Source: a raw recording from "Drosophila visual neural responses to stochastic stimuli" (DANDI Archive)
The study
The authors alter ion channel expression in single cell types of the Drosophila motion-detection circuit and ask how the timing of excitatory and inhibitory inputs affects the speed tuning of motion detection. T4 cells, selective for moving light edges, receive excitation from Mi1 and Tm3 and inhibition from Mi4 and CT1.

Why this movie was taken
It is one of many recordings made to measure the responses of individual cell types to visual stimuli, with and without manipulation. This is a control female fly, no manipulation listed (Mi1_GC6f_Axons). Axons of Mi1 neurons in the optic lobe of the living fly express GCaMP6f, brighter when calcium rises; two-photon imaging, 930 nm excitation. One fluorescence panel. The session used visual stimuli, but what was shown during this clip, and when, is not stored. Horizontal stripes or uniform background flicker are probably stray stimulus light. The clip covers raw frames 1-780 of 6980, 4 averaged per frame: 195 frames, 0 to 59.69 s, about 0.31 s apart, assuming the stated 13 Hz (the series header says 3 Hz, taken to be an error). Averaging hides faster changes. Frames appear already motion-corrected, which can leave black margins and jumps; 1 px smoothing, fixed contrast, gamma 0.9, enlarged 2x. Scale not recorded; the picture may be rotated or mirrored.

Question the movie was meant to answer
Does calcium in the Mi1 axons of a control fly change during a session with visual stimuli, and if so, where and with what time course?

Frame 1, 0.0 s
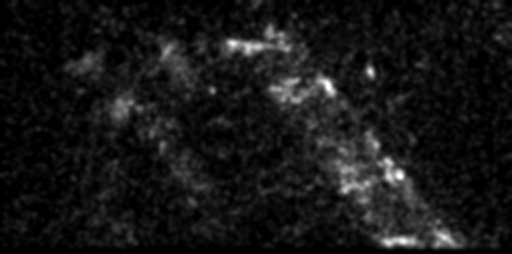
Mi1 neurons repeat once per column across the fly's medulla, each carrying the signal from one point in visual space. From other work, photoreceptor signals reach Mi1 largely through L1, a glutamatergic cell that hyperpolarises when light comes on, so the sign must invert for Mi1 to respond to light increases. That inversion needs the glutamate-gated chloride channel GluClα, but Mi1 keeps its ON response when GluClα is lost from Mi1 alone, so it is spread over several synapses and also uses GABA (PMC6845231). Depolarisation opens voltage-gated calcium channels, and calcium entry drives acetylcholine release from the axon terminals in the deep medulla (layers M9–10) onto T4 dendrites. There, T4 combines Mi1 and Tm3 excitation with Mi4 and CT1 inhibition, so the timing of Mi1 output helps set which speeds T4 prefers. GCaMP6f follows calcium in these axons, and this unmanipulated fly provides the normal reference.

At the start, the labelled processes form an obliquely running, curved band with bright clumps along two rough margins, plus a dimmer, more diffuse band separated from it by dark neuropil. This fits Mi1 arbors confined to particular medulla layers, though I cannot assign the layers from this frame; the clumps are probably varicosities or terminals of neighbouring columns. Signal is patchy, with some clumps much brighter than others. One frame cannot separate high calcium from dense expression or better focus, so it serves only as a starting level, not proof of rest or of a response.

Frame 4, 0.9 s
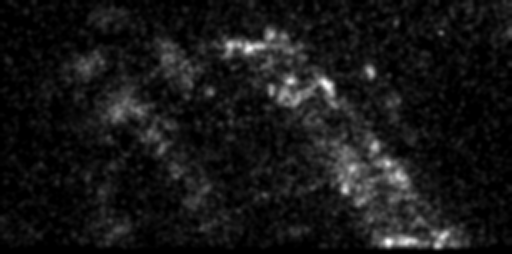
The Mi1 axons show no calcium rise or fall that clearly stands out over this first second. The same clumps stay lit in every frame along both margins of the main band, as does the isolated spot beside it, so their pattern probably reflects where the sensor-filled varicosities lie plus a standing calcium level, rather than brief bursts of activity. One clump on the outer margin is dimmer after the first frame, and the diffuse band looks slightly fuller at the end, but both changes are about the size of the frame-to-frame flicker.

This does not show that the cells are silent. Each Mi1 views its own point in space, so neighbouring columns could respond at different times with no band-wide signal, and small or fast transients could be lost in the averaging and photon noise.

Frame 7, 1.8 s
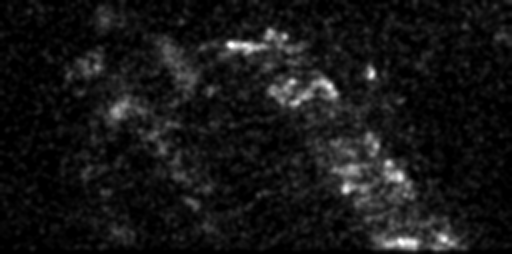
The Mi1 axons still show no clear calcium response. The brightest varicosities persist at both ends of the main band, and the looped group of processes between them keeps its outline while individual beads trade brightness from frame to frame, without a steady rise or decay.

The finer arbor between the clumps, and the separate diffuse band, look slightly dimmer by the end. The fuller signal noted there at 0.9 s therefore did not build into a response. A small, shared calcium fall would fit Mi1 cells receiving less ON drive, but the bright clumps do not dim with the arbor, and the loop's outline becomes crisper. A slight shift of the tissue through the focal plane, or photon noise, could explain this equally well.

So far the stable pattern mainly maps sensor-filled arbor. A dimming that continued over the next frames while the clumps also fell would favour calcium.

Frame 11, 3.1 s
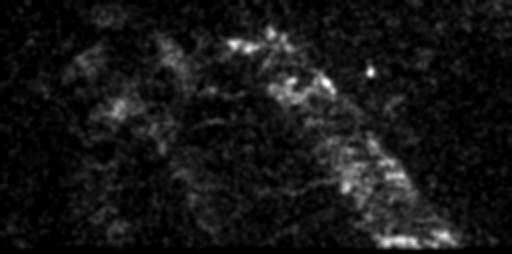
The Mi1 axons still show no clear stimulus-like calcium response, but their wiring is easier to see. By 3.1 s, thin neurites cross the dark neuropil between the diffuse band and the main band, one of them reaching the main band's inner edge. They are probably axon shafts of single columns linking Mi1 arbors in different medulla layers, which would make the two bands parts of the same cells. A faint trace of one was already present at 1.8 s, so this is more likely a slight change in focal plane than calcium spreading along the axons.

The finer arbor of the main band fills in modestly from about 2.2 s, while its brightest clumps do not rise together. The dimming noted at 1.8 s therefore did not continue, which weakens a sustained calcium fall. A small calcium rise in the fine terminals remains possible, but the isolated spot flickers on and off without a trend, so small focus shifts or noise could explain much of this.

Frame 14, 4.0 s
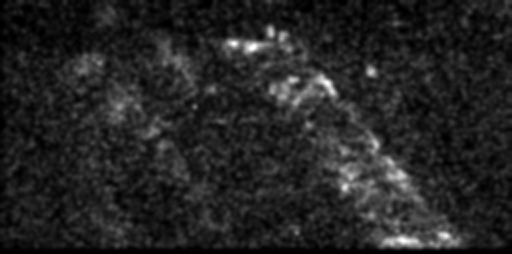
The Mi1 axons show no calcium response that can be separated from tissue movement. The isolated spot stretches at 3.4 s, dims and smears at 3.7 s, then is compact again at 4.0 s, while the looped varicosities blur and sharpen with it. Structures this far apart changing together fits brain motion through the focal plane better than columns firing independently. The axon shafts crossing between the bands are hard to follow at 3.7 s but are not lost, so they neither strengthen nor weaken this reading.

By 4.0 s a thin process stands out along the outer margin of the main band, probably a neurite brought into focus, whereas the finer arbor beside it does not brighten.

At 4.0 s the background also rises everywhere, including the unlabelled neuropil, so this is probably stray stimulus light and not sensor signal. Its intermediate level suggests the light came on partway through this averaged frame. If the display did brighten, ON-responsive Mi1 terminals in the lit columns should soon gain calcium above this haze; no such gain is visible yet.

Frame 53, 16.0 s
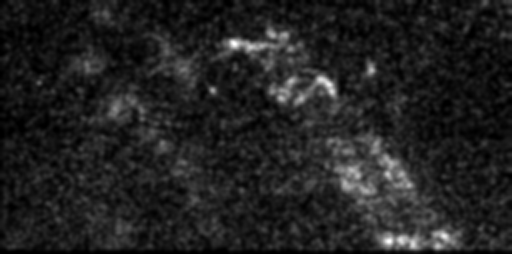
Mi1 axons now respond to light. The background rises across labelled and unlabelled neuropil alike for about 2 s, starting near 4.0, 8.0 and 12.0 s, so the fly probably saw a light step repeating every 4 s. In the first full frame after each onset, at 4.3, 8.3 and 12.3 s, the terminal group at the end of the main band beside the loop flares above this haze, by at least 140%, at least 125% and about 100% of its level just before. The first two flares reach the display ceiling, so these are lower limits. The rise then fades to within 10–30% of baseline in under a second, while the haze continues. This is the polarity expected of an ON cell. A fast peak followed by decline matches Mi1 flash responses reported elsewhere, where GABAergic C2 feedback limits the peak (PMC13211874).

The columns differ. At the first flash the loop gains nearly 60%, and the mid-band terminals gain about 64%, peaking one frame later at 4.6 s. At the second and third flashes the loop gains 20% or less and the mid-band shows nothing clear. Adaptation in those columns, or surround inhibition, could explain that. Mid-band terminals also brighten about 37% at 6.5 s, just after light-off, but this does not recur at the next two offsets; a release from inhibition is possible, as is movement. The diffuse band shows no clear response.

Movement does not explain the end group: it flares in time with each light onset, and total signal around it rises too. By 16.0 s it is slightly below its starting level, and the background is beginning to rise again.

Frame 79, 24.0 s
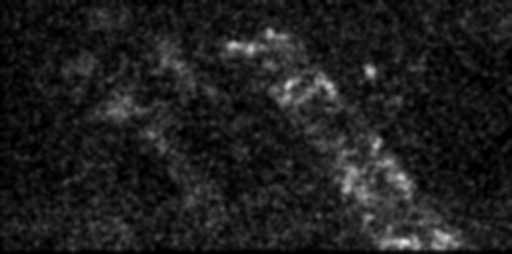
The same Mi1 terminals respond to two more light steps, each with a brief calcium rise. The background goes up at about 16.0 and 20.0 s, stays up for roughly 2 s, and is back near its dark level by 18.2 and 22.2 s. In the first full frame of light, at 16.3 and 20.3 s, the end group beside the loop rises about 62% and 87% above its level just before, after allowing for haze, and is back near baseline within about 0.9 s while the light remains. The terminals therefore signal the onset far more than the steady brightness. These peaks are smaller than those at 4.3 and 8.3 s, which fits adaptation in Mi1 or its inputs, although the gain is not strictly decreasing: the response at 20.3 s exceeds the one at 16.3 s.

The loop and the mid-band terminals show no increase that stands out from their frame-to-frame scatter, so the repeatable response is confined to one or a few columns. The light may not reach the receptive fields of the others, or inhibition from their surrounds may cancel it; nothing here separates these.

The loop changes shape and the fine arbor below it comes and goes, so tissue still moves through focus, but those changes are not locked to the light. At 24.0 s the background is rising again, as the 4 s rhythm predicts, with no terminal response yet.

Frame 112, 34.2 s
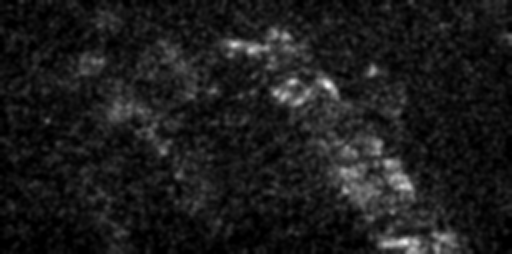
The Mi1 terminals beside the loop respond to three further light steps, so their ON response has settled to a smaller but reliable size. The background rises at about 24.0, 28.0 and 32.0 s and drops about 2 s later each time, continuing the 4 s repeat; by 34.2 s it is falling back to dark. In the first full frame of light, at 24.3, 28.3 and 32.3 s, the end group gains about 53%, 71% and 60% above its level just before, then is back to within about 12% in 0.6 s and near baseline soon after. The lit period outlasts the calcium rise by about a second. Mi1 output in this column is therefore probably strongest at the brightening itself, which would give T4 a sharply timed excitatory input.

The gain no longer falls steadily from flash to flash, so whatever reduced it earlier has mostly reached a plateau. Adaptation in photoreceptors, L1 or Mi1 could do this, as could feedback inhibition.

The loop and mid-band terminals again show no clear rise at light onset. The mid-band is faint at 31.1 s, in the dark, and recovers by 31.7 s; the loop blurs at 32.3 s and sharpens again later. Such changes fit movement through focus, but they cannot explain brightening in the end group that falls on the light onset three times in a row.

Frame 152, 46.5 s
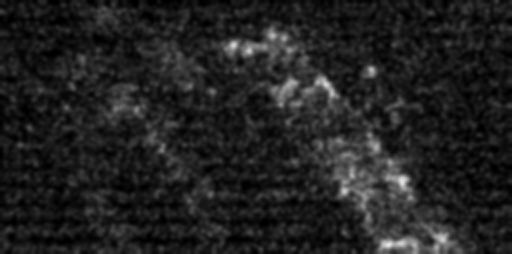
Calcium in the responding Mi1 terminals now rises and stays raised during a new, rapidly varying stimulus. The flash rhythm ends: the background is dark from 34.5 s, then from about 36.3 s holds an intermediate, steady level until 41.5 s. The terminals beside the loop show no clear ON peak at that change and stay near their dark level, as expected if Mi1 has little response to a smaller step or to steady light. From 41.8 to 46.2 s the background jumps from frame to frame and is uneven within single frames, so the display was probably changing faster than the frames can follow. Over that period the end group averages about 42% above its level during the steady light, with fluctuations, and at 46.5 s it is back at that level as the background steadies.

Mean background is almost the same before and during the fluctuations, so brightness alone cannot account for the rise. Mi1 is probably responding to contrast, with GCaMP6f summing ON transients too close together to separate.

The loop gains only a few percent and the mid-band terminals nothing measurable, so the response stays in the column or columns that followed the flashes. The loop still changes shape, losing its closed ring by 46.5 s, which is probably movement; a focus shift that began and ended with the stimulus would be needed to mimic the calcium rise. Fine stripes also occur in the steady light, so they probably reflect how the display produces an intermediate brightness.

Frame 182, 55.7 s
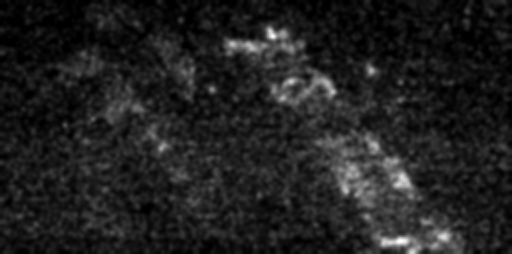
The responding Mi1 terminals repeat their sustained calcium rise when the stimulus starts varying again. From 46.5 to 51.1 s the background is nearly steady and the end group beside the loop stays at its baseline. At 51.4 s the background begins to jump irregularly, and in that same frame the terminals rise by about two thirds, reaching nearly 80% above baseline at 51.7 s, when the background is actually low. They then fluctuate around a mean of about 45% above baseline until 55.4 s, with dips such as those at 52.6 and 55.1 s, and fall to baseline at 55.7 s for at least that frame.

This is the second rise that starts with rapid luminance change, about 10 s after the first, and again mean background is close to its steady level. It supports Mi1 following contrast or repeated light increments rather than average brightness. The strong start may be an onset response that then partly adapts. Frame by frame, terminal signal does not follow background, which is expected if the display changes faster than each averaged frame and stray light does not report what this column sees.

The loop and mid-band terminals show no average rise, so the response again stays in one or a few columns. The loop regains its ring by 55.7 s, so its broken outline at 46.5 s was temporary and probably due to focus.

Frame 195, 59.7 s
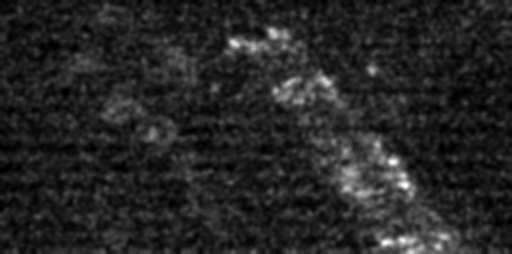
The responding Mi1 terminals return to baseline as the irregular stimulus ends. The end group beside the loop is still raised at 56.0 and 56.3 s, drops by 56.9 s, and then stays near baseline to the end. The background stops jumping at about 56.3 s and holds a nearly steady intermediate level, so calcium falls within about 0.6 s of losing the varying light. This short decay matches the fall after the earlier flashes and again separates Mi1's response from steady brightness. The small later ups and downs are within ordinary scatter.

The loop and the mid-band terminals show no matching fall, which keeps the response local. Two rounded profiles in the diffuse band at 59.7 s are probably single-column arbors cut across by a slight focus change, not newly active ones.

Over the minute, the baseline of the responding terminals, the loop and the diffuse band drifts down by about a fifth, while the mid-band and lower terminals change little. Bleaching alone should affect them all, so focus drift or a lower standing calcium level probably contributes. Fine stripes persist in the steady light and probably come from the display. Regional traces already show a reproducible response; single terminals and latencies under 0.3 s would need unaveraged traces aligned with the stimulus record.

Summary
Mi1 neurons relay light increases to T4: L1 hyperpolarises when light comes on, a sign inversion spread over several synapses depolarises Mi1 (PMC6845231), and calcium entry at Mi1 terminals drives acetylcholine release. Stray light suggests the fly saw eight light steps, each about 2 s long, starting every 4 s from 4.0 to 32.0 s. One terminal group at an end of the main band, beside the loop, answered all eight, peaking in the first full frame of light, at 4.3, 8.3, 12.3, 16.3, 20.3, 24.3, 28.3 and 32.3 s. Its calcium signal rose by at least 140% at the first flash (display ceiling), about 100% at the third, and 53–87% from the fourth onward, then fell to near baseline in about a second while the light stayed on. The loop and mid-band terminals joined strongly only at the first flash. During steady intermediate light from about 36 s the group stayed near baseline, but it rose by roughly 42–46% during two spells of rapidly varying light, 41.8–46.2 s and 51.4–56.3 s. Baseline drifts down unevenly by up to about a fifth, so bleaching is at most part of it. Movement still alters the loop and fine arbor.

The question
Yes: Mi1 calcium changes reproducibly, in a small part of the labelled field. The response is an ON transient in one or a few columns, plus a sustained rise with fluctuating light. Haze cannot explain it, because the signal rises far above haze measured in unlabelled neuropil, falls while haze persists, and is strong at 51.7 s when haze is low. Movement is an unlikely cause, because total signal in a wide window around the group rises at all eight onsets while the later flashes leave the rest of the band unchanged. The loop rose nearly 60% and the mid-band about 64% at the first flash; the diffuse band showed no clear response. What the fly saw is inferred from stray light, and latency is known only to within about 0.3 s.

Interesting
First, the peaks shrink over the first four flashes, then level off with some variation. Baseline also drifts down, but the gain relative to baseline falls too, so drift alone does not explain it. Adaptation in Mi1 or its inputs is likely; moderately sure. Repeating the identical flash after rests of different lengths, with per-terminal traces, would test recovery.

Second, calcium rises at the brightening and is largely gone before the light ends. Mi1 terminals therefore signal onset more than steady brightness, which could sharpen excitation timing onto T4. Other work reports a transient, then a plateau, in Mi1, with C2 feedback inhibition limiting the peak (PMC13211874). Fairly sure of the brevity, less of its cause here. Light steps of varied duration, recorded unaveraged with C2 silenced or intact, would test it.

Third, varying light keeps calcium raised although mean background matches the steady light before it. This favours contrast, or summed ON transients, over brightness. Fairly sure that the rise is tied to the stimulus, tentative about summation; varying flicker rate and contrast would test it.

Fourth, most columns went quiet after the first flash, and the mid-band terminals brightened once just after the first light-off. Receptive fields off the stimulus, surround inhibition or adaptation could explain the silence. Tentative. Mapping each column's receptive field before the flashes would separate these.

